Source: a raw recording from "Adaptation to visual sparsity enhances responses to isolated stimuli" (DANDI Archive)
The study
The authors image genetically targeted neurons of the motion-vision pathways in living, head-fixed female Drosophila (2-7 days old) by two-photon microscopy while the fly views light and dark patterns. They ask how ON (brightening) and OFF (darkening) pathway neurons adapt to stimulus sparsity, that is, whether contrast changes are rare and isolated or dense.

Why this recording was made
It is one of many across cell types (others include Tm1 and Mi1), and was not chosen for what it shows. Here a SPARC-labelled subset of direction-selective T4/T5 neurons expresses GCaMP6f (brighter = more calcium; listed genotype nSyb-PhiC31; R59E08 SPARC-D-GC6f; R42F06). One optic-lobe plane, 930 nm excitation. Top: fluorescence. Bottom: change from each pixel's median in this clip (grey none, white brighter, black dimmer). It is the first minute (0-59.69 s) of about 17 min; 195 frames, each averaging 4 raw frames, about 0.31 s apart at the stated 13 frames/s (the file also lists 3). Background-subtracted and smoothed; no added correction for motion or bleaching. Stimulus identity and times, scale and orientation are not recorded. Speckle is photon noise; paired black and white edges may be tissue motion, faint stripes stray stimulus light.
Question for this movie: does fluorescence in the labelled neurons change during this minute, and if so where, when and in which direction?

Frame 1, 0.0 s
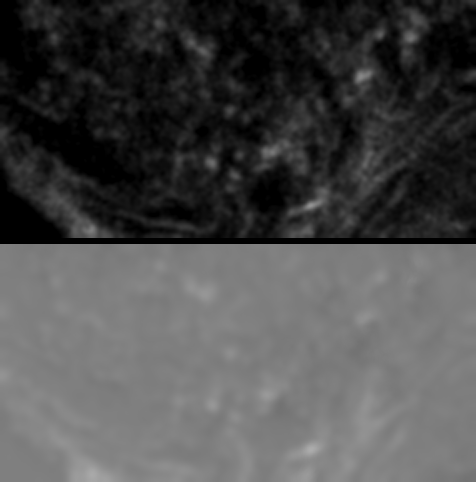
T4 and T5 neurons are the first strongly direction-selective cells in the fly's motion pathway. From other work, T4 dendrites in the medulla compare ON inputs, including Mi1, from neighbouring points in visual space, while T5 dendrites in the lobula do the same with OFF inputs such as Tm1. Both send axons to the four direction-tuned layers of the lobula plate. A preferred moving edge depolarises the cell, calcium enters through voltage-gated channels, and GCaMP6f brightens within a fraction of a second but decays more slowly. SPARC labels only a subset, so single arbors can stand out. The experiment asks whether responses depend on how rare or dense contrast changes are.

At this moment the labelled neurons show mostly low fluorescence: scattered puncta, probably terminals or dendritic tufts, and one brighter short process beside a dark, unlabelled pocket. Faint fibres nearby and the band along the tissue edge may be neurites, or partly autofluorescent tissue. The short process, several puncta and the edge band are all modestly above their median for the minute. That could be calcium elevated at the start, but a rise shared with the edge band also fits later bleaching or a small focal shift, so one frame cannot establish a visual response.

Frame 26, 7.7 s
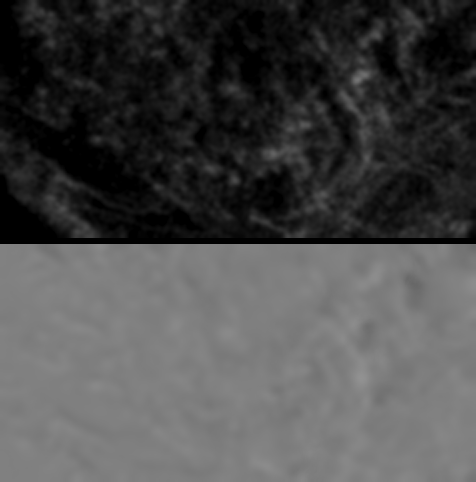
The labelled neurons show no sustained calcium rise over these 7.7 s; they only settle from a brighter start. The process beside the dark pocket and the edge band brighten slightly further at 0.3 s, then fall by about 1.5 s, and the nearby fibres dim with them. A fall of about a second is the right speed for calcium clearance and GCaMP6f decay. However, the section also moves slightly sideways in the first second, and the fine pattern of the edge band has not yet taken its later form, so a small settling of the brain could produce the same dimming. The frames do not separate the two. Slow bleaching, which I raised earlier, fits poorly, because brightness then stays nearly level.

Different thin neurites come into view briefly at separate places, and by 7.7 s a curved process runs along the dark cleft, with light and dark flanks that suggest displacement. Meanwhile the terminal-like cluster above the pocket and the bright spot beyond the cleft persist near their median level, probably resting GCaMP6f fluorescence. Brief activity in single neurites remains possible, but nothing here establishes it.

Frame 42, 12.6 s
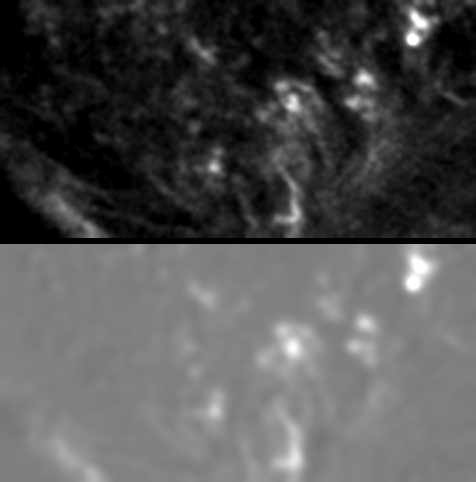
Labelled T4/T5 neurons now give the first convincing calcium rises, and these travel through neighbouring arbors in order. The brain moves slightly near 8.6 s, but the first puncta to brighten follow one another too neatly for a shift: puncta in the strip of neuropil beside the pocket at 9.5 s, three terminal-like puncta at the pocket's edge at 10.2 s, then the bent neurite at 10.5 s. The three puncta are gone by 11.1 s while the neuropil arching over the pocket stays in place.

A stronger run then starts at the end of the neuropil farthest from the pocket. Puncta there light up at 11.4 s, a group partway along the strip at 11.7 s, puncta beside the pocket at 12.0-12.3 s, and the central cluster from 12.6 s, each earlier group fading as the next one rises. Every group falls to half within about 0.6 s, as calcium clearance and GCaMP6f decay should allow. Retinotopic neurons answering contrast that moves across the eye would fit, but without stimulus times that is a guess.

The paired puncta beyond the cleft climb from about 9 s and reach nearly four times their starting brightness. The bent neurite and edge band also brighten at 12.0-12.3 s, where calcium and slight movement may both contribute.

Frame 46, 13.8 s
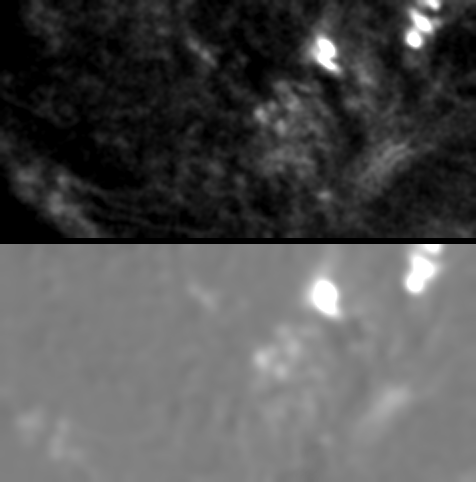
Calcium keeps travelling through T4/T5 arbors in the same order, now from the central cluster to the swellings beyond it. The central cluster is brightest at 12.9-13.2 s as its outer puncta join. The swellings between it and the bright pair, faintly visible at 12.6 s, brighten threefold between 12.9 and 13.2 s and stay bright to 13.8 s. Calcium entry explains that jump better than a new arbor drifting into the section, because the neuropil away from the active cells keeps its pattern. The bright pair stays high too, and a third swelling joins it by 13.5 s.

Behind this front, activity dies away. The central cluster dims to about half by 13.8 s with its outline intact until 13.5 s. The bent neurite, brightest at 12.6 s, loses brightness stepwise over the next 1.2 s, so its fading also suits calcium clearance and GCaMP6f decay rather than a sudden loss of focus.

Together with the steps since 11.4 s, activity has crossed most of the plane in about 2 s. T4/T5 terminals form a topographic map in the lobula plate [PMC5047565], so contrast crossing neighbouring receptive fields could produce this order, but that remains a guess.

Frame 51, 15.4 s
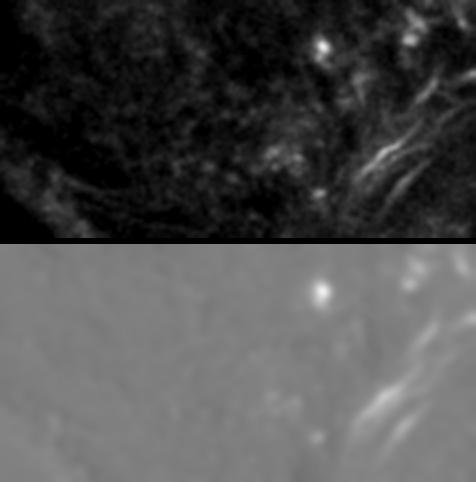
Calcium now falls in the two groups of terminal-like swellings that were so active, while it probably rises in the fibres across the cleft. The swellings and the bright pair dim stepwise in place, halving in 1.2-1.5 s from their peaks. Calcium being pumped out and buffered, with GCaMP6f releasing it more slowly than it rose, would give such a decline. That is slower than the 0.6 s seen in the arbors active earlier, so calcium entry here was probably longer.

The parallel fibres become the main bright structures. They are probably bundled T4/T5 neurites, perhaps axons running between neuropils. Their summed brightness climbs smoothly from 13.8 s, is highest at 14.8-15.1 s and is about twice its level of 11.7 s. The neuropil near the edge band and above the pocket keeps its resting pattern over the same frames, so a change of focus across the plane is not needed, and calcium in the fibres fits better. Individual strands look sharper at 14.5 and 15.4 s and blurred at 14.8 s, but the total does not fall with the blur. That brief blurring, and the flicker of a punctum near the pocket, suits small movements.

A spot at the tissue margin beyond the fibres also brightens to 15.4 s, so activity may be leaving this part of the plane last.

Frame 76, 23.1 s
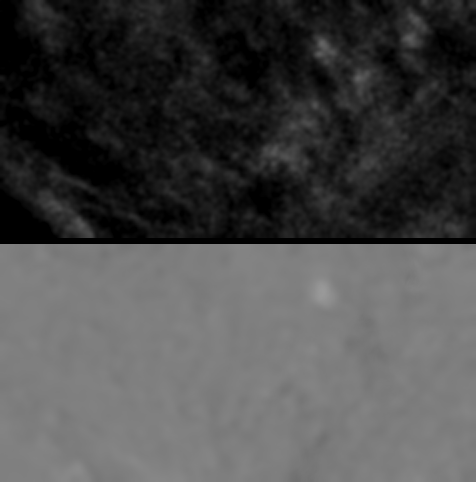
Most labelled T4/T5 neurites return toward resting calcium, but part of one group becomes active again on the way. Between 17.8 and 19.7 s, puncta and a small arc at the top of the central cluster brighten, at the same place as the puncta that shone near 12.9 s but about half as strongly. They stay up to 20.6 s and are gone by 23.1 s, while the arch of neuropil over the pocket stays near its median. A second, weaker calcium rise in one or a few of the same arbors fits better than a change shared by the whole plane. Curved neurites and puncta at the opposite tissue margin also appear, strongest near 20.3 s and gone by 21.8 s; calcium or a process drifting into the section could explain them.

The brightest swelling holds a plateau from about 16 to 18.5 s, then falls by 19.4 s to near its resting level, with a small rise at 23.1 s. The plateau outlasts GCaMP6f decay alone, so calcium entry probably continued or recurred. The fibre bundle's total brightness declines smoothly to its resting level by 17.8 s, consistent with calcium clearance. Its outer strand looks clearer again at 19.1 and 21.8 s, when the whole tissue sharpens, which is movement rather than activity.

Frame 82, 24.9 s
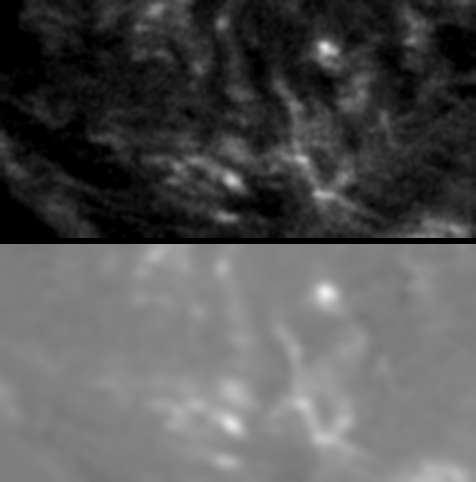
Calcium sweeps through neighbouring T4/T5 arbors in order for a second time, again toward the pocket. A branched process beside the dark gap separating neuropil from edge band lights up at 23.7 s. Puncta farther toward the pocket join at 24.0 s, flare at 24.3 s, and give way to still farther ones by 24.6 s, while the first process fades. By 24.9 s activity has reached the far end of this strip, and a branching neurite beyond the pocket has more than doubled in brightness.

Each group rises within one or two frames and falls to half within about 0.3-0.6 s, as GCaMP6f should. The edge band holds its pattern and nearly its brightness throughout, so drift cannot readily explain the sweep. The direction matches the run at 11.4-13.5 s and parts of the strip are shared, as would happen if a moving edge crossed the same receptive fields again, but the stimulus is unknown.

The persistent swelling brightens again by 24.6 s, supporting renewed calcium entry. The thin process along the gap, visible from 23.4 to 24.0 s, could partly reflect refocusing. The branching neurite lights up next in line after the strip, so calcium is the simpler reading there, although slight movement is possible.

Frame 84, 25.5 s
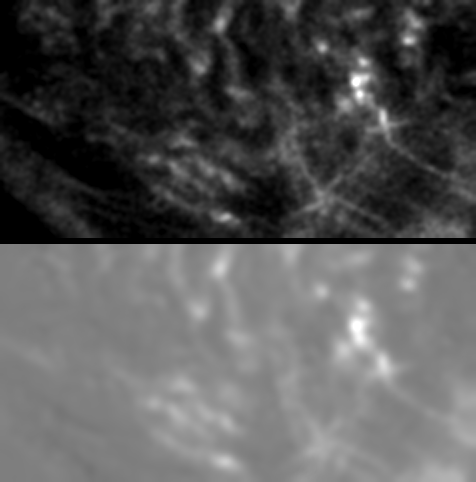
The calcium sweep passes the pocket and reaches T4/T5 arbors beyond the cleft. As the strip's brightest punctum fades, the branching neurite beyond the pocket peaks at 24.9-25.2 s. Terminal-like puncta beside the persistent swelling, and the swelling at the tip of a thin neurite leading away from them, brighten at 25.2 s and become the brightest structures at 25.5 s. The persistent swelling dims over the same frames. Such a relay suits arbors at different phases of calcium entry and clearance, and it continues the order of the earlier steps. The puncta may be boutons on one axon.

Around these arbors most of the plane also gains brightness, with almost nothing becoming dimmer, and the middle of the tissue is affected most. The edge band keeps its fine pattern and only shifts slightly sideways. A widespread calcium rise in fine processes therefore fits better than the section moving to another depth.

The branching neurite looks like a thick fork at 24.9 s and like thinner, crossing fibres at 25.5 s. Neurites do not remodel that fast, but calcium can reveal dim branches that were invisible at rest, and different neurites can peak at different times. Small movement may sharpen them as well.

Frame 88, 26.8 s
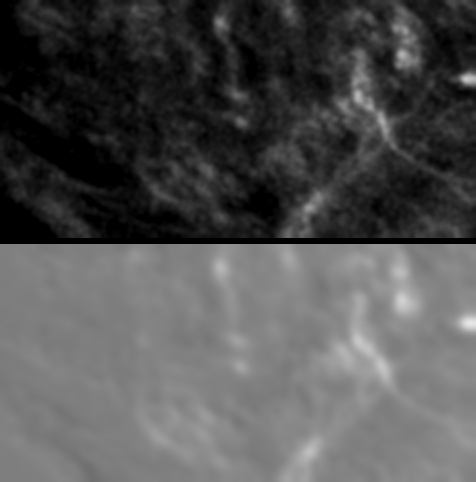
Calcium finishes falling in the swept T4/T5 arbors. The strip's lower punctum dims by 25.8 s and is lost by about 26.5 s, and the rest fades gradually. The wider brightening across the tissue declines over the same second or so, as calcium clearance and GCaMP6f decay should allow.

The new boutons drop to little over half by 25.8 s and then stay modestly raised to 26.8 s. A fall that quick is possible for calcium, but the tissue also shifts by a small amount at 25.8-26.2 s, so movement may add to it. The boutons merge into a column continuous with their neurite, which supports their belonging to one neuron. The crossing fibres beyond the pocket give way to a single thicker process, and the edge band is dimmer than before the sweep while keeping its pattern, so a slight change of depth is possible here. The persistent swelling is down to its resting level by 26.5 s.

A swelling at the field margin beyond these arbors goes from faint at 26.5 s to very bright at 26.8 s. It lies where a spot brightened at 15.4 s, also after activity had crossed the plane, so calcium entry in an arbor that responds last is likely. It is cut off by the field edge, and movement cannot be fully excluded.

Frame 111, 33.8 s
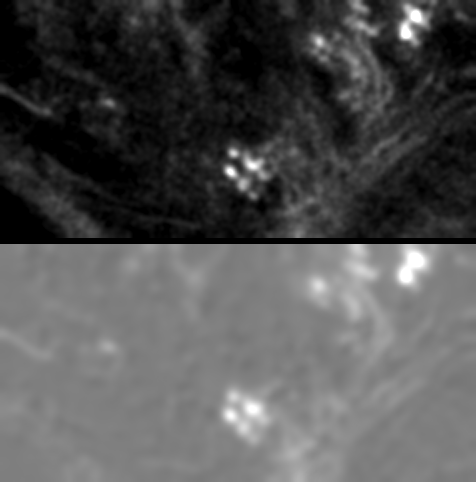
Labelled T4/T5 neurons go through a quiet spell, then calcium rises strongly in separate arbors within about half a second. From 28.6 to 32.6 s most arbors settle near their median. The swelling at the margin is brightest near 27.4 s, holds its place and is much weaker by 28.6 s, consistent with calcium clearance. The neurite beyond the pocket alternates between thick and fine fibres with little brightness gain, which looks like movement.

The new rises are staggered. The fibre bundle beyond the cleft brightens first, at 32.9-33.2 s, then the bright pair beyond the cleft at 33.5 s, and then a compact cluster of about six boutons beside the pocket, faint at 33.5 s and intense by 33.8 s. The pair sits where it shone near 12.6 s and some of the boutons where the three puncta lit up at 10.2 s, so the same arbors are probably active again.

The section shifts slightly and the edge band is brighter than at 32.6 s, so movement contributes something, including perhaps to a thin neurite that appears at the far tissue margin. The boutons rise about sixfold in two steps, though, while the edge band's fine pattern persists, so calcium entry probably dominates. A shared or moving visual input could recruit them, but that is a guess.

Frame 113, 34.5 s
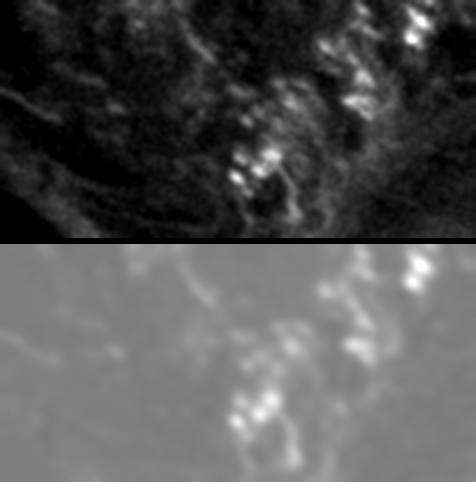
Calcium stays high in the bouton cluster beside the pocket and begins to rise in the neuropil above it. The boutons peak at 34.2 s, and by 34.5 s most have dimmed, although the one nearest the neurite remains bright. A bent neurite strengthens at 34.2 s, leading from the cluster along the pocket, so at least some of these boutons may belong to one T4/T5 axon. The same neurite was bright near 12.3 s, which makes calcium in it plausible, although slight refocusing could add to its appearance.

Other arbors change on a different schedule. Swellings between the cluster and the bright pair strengthen by 34.2 s, and the one nearest the cleft broadens by 34.5 s. A patch of puncta above the pocket then emerges, more than doubling between 34.2 and 34.5 s where the central cluster lies. The fibre bundle is already back near its earlier level. Staggered calcium entry explains this order, whereas a change of focus should alter these places together.

The tissue does move sideways a little between these frames, and the pair, the boutons and a distant neurite shift with it. That movement is small compared with the brightness changes, and the edge band and the fibres beside it keep their pattern, so it makes positions less exact without explaining the sequence.

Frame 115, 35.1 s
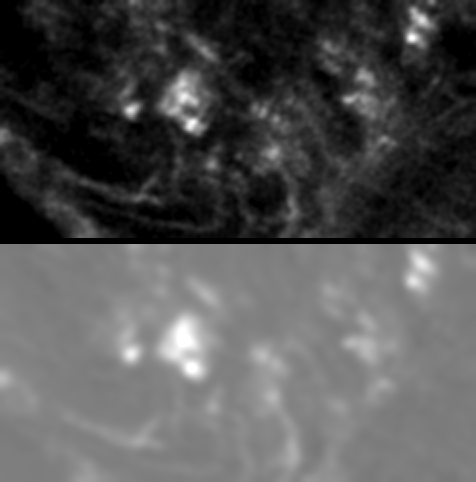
Calcium surges in a new T4/T5 arbor while activity in the arbors beside the pocket dies away. A compact tuft of boutons, lying across the neuropil from the pocket on the side toward the edge band, is only faint haze at 34.5 s and is the brightest structure by 34.8 s. The pocket and the neurites flanking it hold their places across that step, so calcium entry explains the jump better than drift. The tuft keeps its outline and stays bright to 35.1 s.

Over the same step most pocket boutons fade, which supports clearance as part of their dimming. Puncta above them and a short process beside the tuft flare at 34.8 s and weaken by 35.1 s, when a spot still farther from the pocket lights up. Activity thus appears to spread away from the pocket, as successive retinotopic responses might, though the stimulus is unknown. That last spot is less certain, because forked fibres along the dark gap sharpen and the edge band brightens with it, indicating refocusing.

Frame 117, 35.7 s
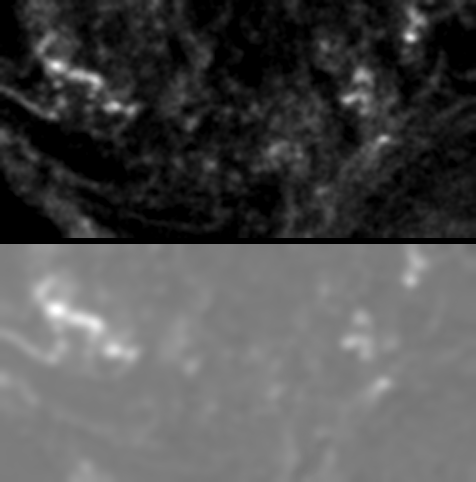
Calcium activity keeps travelling away from the pocket through successive T4/T5 arbors. The tuft of boutons dims sharply by 35.4 s while its outline lingers, then is nearly gone by 35.7 s. As it falls, a chain of boutons farther out lights up at 35.4 s, continuing from the spot that appeared at 35.1 s. By 35.7 s the chain's near end has weakened, its far end is brightest and a small arc beyond it has joined. The forked fibres and edge band are little changed at 35.4 s, so calcium entry explains the jump better than drift, and the 35.1 s spot now looks more like real activity than I allowed.

This runs opposite to the sweep at 24 s, which moved toward the pocket. Edges moving in opposite directions, recruiting differently tuned cells, could do this, but that is a guess.

The forked fibres fade by 35.7 s, so some late dimming is probably refocusing. The thin process near the chain may have drifted in. Swellings beyond the pocket change far less, though the outermost pair dims.

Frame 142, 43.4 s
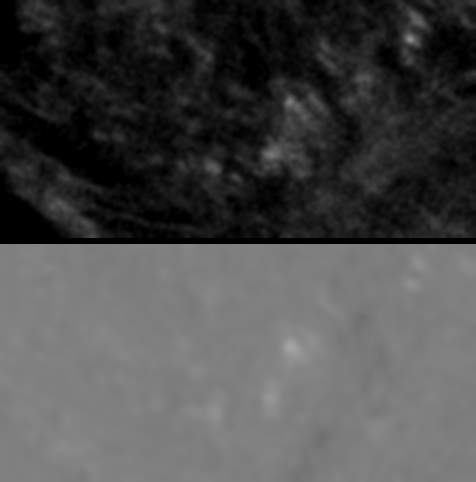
The outward-travelling calcium activity reaches its last T4/T5 arbors and ends, and the main response moves elsewhere. The bright chain fades from 36.0 s while a short group of boutons nearer the dark gap still rises, brightest at 36.3 s, where puncta had shone at 11.4 s. It has faded by 38.2 s and is lost by 39.4 s. The edge band persists, so calcium clearance probably explains the fall.

Meanwhile a swelling between the pocket and the bright pair starts to brighten at 36.9 s and stays intense from 37.2 to 39.7 s. It falls by 40.6 s, rises again to about half that height at 40.9-41.5 s and is near its median by 42.5 s. It far outshines its neighbours, and a plateau of about 2.5 s followed by a second rise outlasts a single brief transient, suggesting continued or repeated calcium entry in one or a few arbors.

Puncta flanking the pocket brighten twice, at 39.1 and 41.8 s, to more than three times their resting level on the edge-band side, at the site active near 12.3 s. Calcium probably contributes. The edge band brightens during both episodes and a thin neurite bending toward the pocket appears with the first, at 37.5 s, so movement may add to them. By 43.4 s most arbors are quiet, with only a small rise above the pocket.

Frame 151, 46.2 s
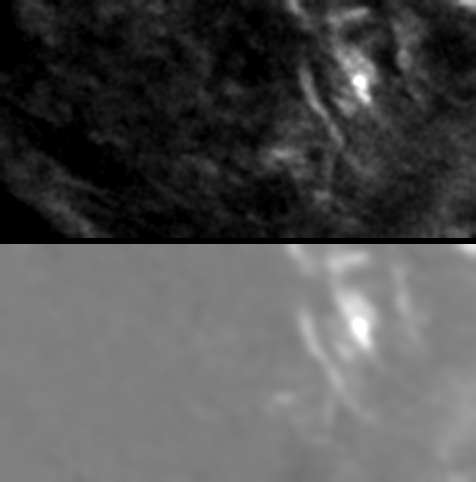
Labelled T4/T5 neurons stay mostly quiet until 45.5 s, and then calcium rises in arbors beyond the cleft. The small rise above the pocket fades by 44.9 s. The pair beyond the cleft brightens from 44.0 to 44.6 s and settles by 45.2 s, probably a brief, weak calcium transient. At 45.5 s fine fibres sharpen and a strand of the bundle appears, which may be slight movement or early activity.

From 45.8 s a long smooth neurite lights up along the cleft, with other processes beyond it, and the swelling beyond the cleft more than triples by 46.2 s. The neuropil toward the edge band does not shift or change its pattern during these steps, and very little of the tissue becomes dimmer. A depth shift of the brain should replace structures across the plane and lose some of them. Calcium filling sparse neurites that are too dim to see at rest gives this one-sided, local gain instead, so that is the better explanation. The rise begins at the side of the plane where the activity at 33-34 s also began.

A local tilt of the tissue cannot be ruled out, because nothing here reports depth directly.

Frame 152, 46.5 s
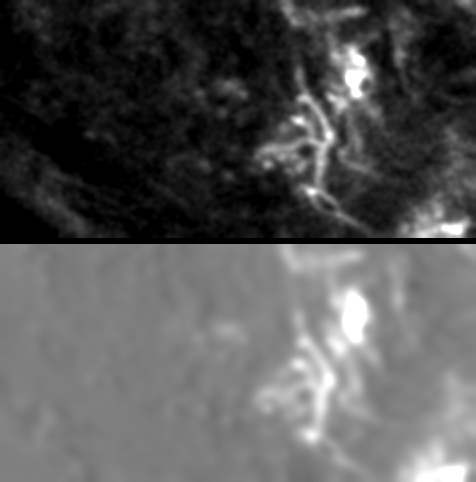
Calcium now fills a whole branched T4/T5 arbor, while the tissue also jumps slightly sideways. The smooth neurite along the cleft becomes a stem with small swellings, a side branch toward the pocket and fibres that enclose a small gap before running on beyond it. Around the stem brightness roughly doubles within 0.3 s, to about three times its resting level. The side branch was already present as haze at 46.2 s, beside the same small unlabelled hole. Calcium does not create branches, but in a sparsely labelled cell with little resting GCaMP6f fluorescence it can make existing ones visible at once. Reduced motion blur helps to show them.

The swelling beyond the cleft broadens and brightens further, and a patch at the field edge more than triples. Near-simultaneous entry into several arbors fits both, although the edge patch could partly have moved in.

The sideways jump is about 2% of the field width. The edge band and the fibres beside it move with it but keep their fine pattern, so the section there is at nearly the same depth. Displacement therefore explains why structures sit in new places, but not why only the arbors beyond and beside the pocket become so bright. The cluster across the neuropil brightens modestly too.

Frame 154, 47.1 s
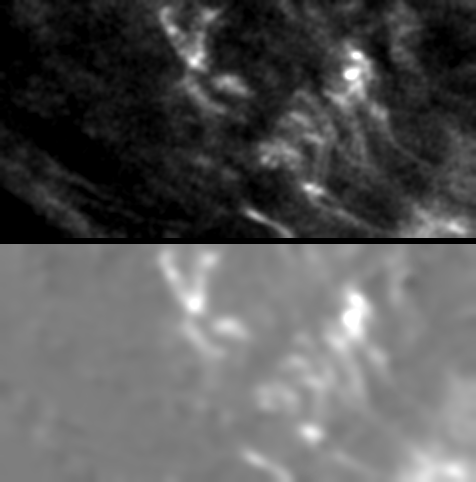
Calcium activity moves on to T4/T5 arbors farther from the cleft, while the first arbors begin to fade. A Y-shaped neurite toward the far tissue margin, not visible at 46.5 s, brightens at 46.8 s and peaks at 47.1 s at about five times its level of 46.5 s. The nearby cluster across the neuropil brightens in place and remains raised. Meanwhile the stem and its branches dim, the swelling beyond the cleft shrinks to two bright spots, and the field-edge patch declines. Rises and falls of this size over half a second suit calcium entry and clearance reported by GCaMP6f, and the order runs away from the cleft, as it did at 34-36 s.

The smooth stem breaks into faint parallel streaks at 46.8 s, with hazy puncta and finer fibres left by 47.1 s. Neurites cannot retract in 0.6 s, so either its calcium falls faster than in its neighbours or a small shift in depth takes it out of the section there. Motion during frame averaging could smear it as well.

The tissue remains displaced sideways by nearly the same amount, and the edge band still matches its earlier pattern, so no large change of depth is evident across the plane. A separate short process that appears below the pocket at 47.1 s may be active or newly in focus.

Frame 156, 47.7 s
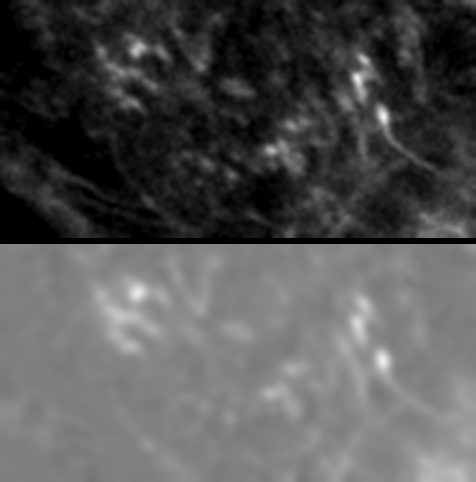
Calcium activity reaches T4/T5 terminals near the far tissue margin, completing a sweep away from the cleft. A group of terminal-like puncta beside the fading Y, on the side toward the edge band, appears at 47.4 s and is brightest at 47.7 s, about seven times its level before the sweep. The Y-shaped neurite has already begun to fall, and the stem region, the swelling beyond the cleft and the field-edge patch keep fading stepwise. The order since 45.8 s is therefore arbors beyond the cleft, the branched arbor beside the pocket, the Y and then these puncta, the same direction as the activity at 34-36 s. An edge moving across neighbouring receptive fields would fit, but the stimulus is unknown.

The dark pocket shows clearly again as the neurites around it dim, and crossing fibres reappear beyond it at 47.4 s. The tissue begins to slide back from its sideways displacement, while the edge band keeps its pattern, so the losses need no departure from focus, although slight refocusing may help.

A swelling at the tip of a thin neurite beyond the cleft brightens over both steps, out of step with its fading neighbours. Calcium entry is likely there, with some sharpening of the neurite. The cluster beside the pocket holds its place but weakens by 47.7 s.

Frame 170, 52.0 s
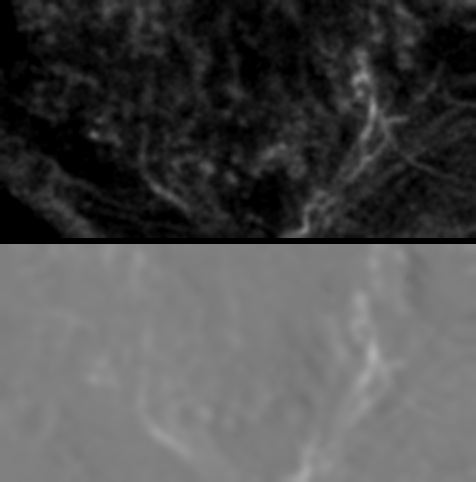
Calcium falls in the swept T4/T5 arbors, and a second, weaker brightening follows in neurites. The puncta beside the former Y lose about half their brightness in 0.3 s and are low by 48.3 s, while the swelling beyond the cleft and its thin neurite hold their place and dim more slowly. The tissue slides back sideways over these seconds without the edge band losing its pattern, so calcium clearance and GCaMP6f decay explain the falls best.

At 49.2 s the tissue blurs and the tip swelling is at its dimmest. From 49.5 to 50.5 s the fibre bundle brightens by about a third, the tip swelling recovers, and two puncta just above it flare at 49.8 s and weaken by 50.5 s. The thin neurite joins the bundle at a branch, so that swelling may be partly a branch cut obliquely rather than a bouton. The bundle then resolves into a fork enclosing a gap by 52.0 s, and a neurite on the far side of the pocket stays visible from about 49.8 s.

These gains again come almost without losses elsewhere and the edge band is unchanged, so renewed calcium in the neurites is a fair reading. Their slow, smooth outlines also suit movement into focus, and without a depth reference the two cannot be separated here.

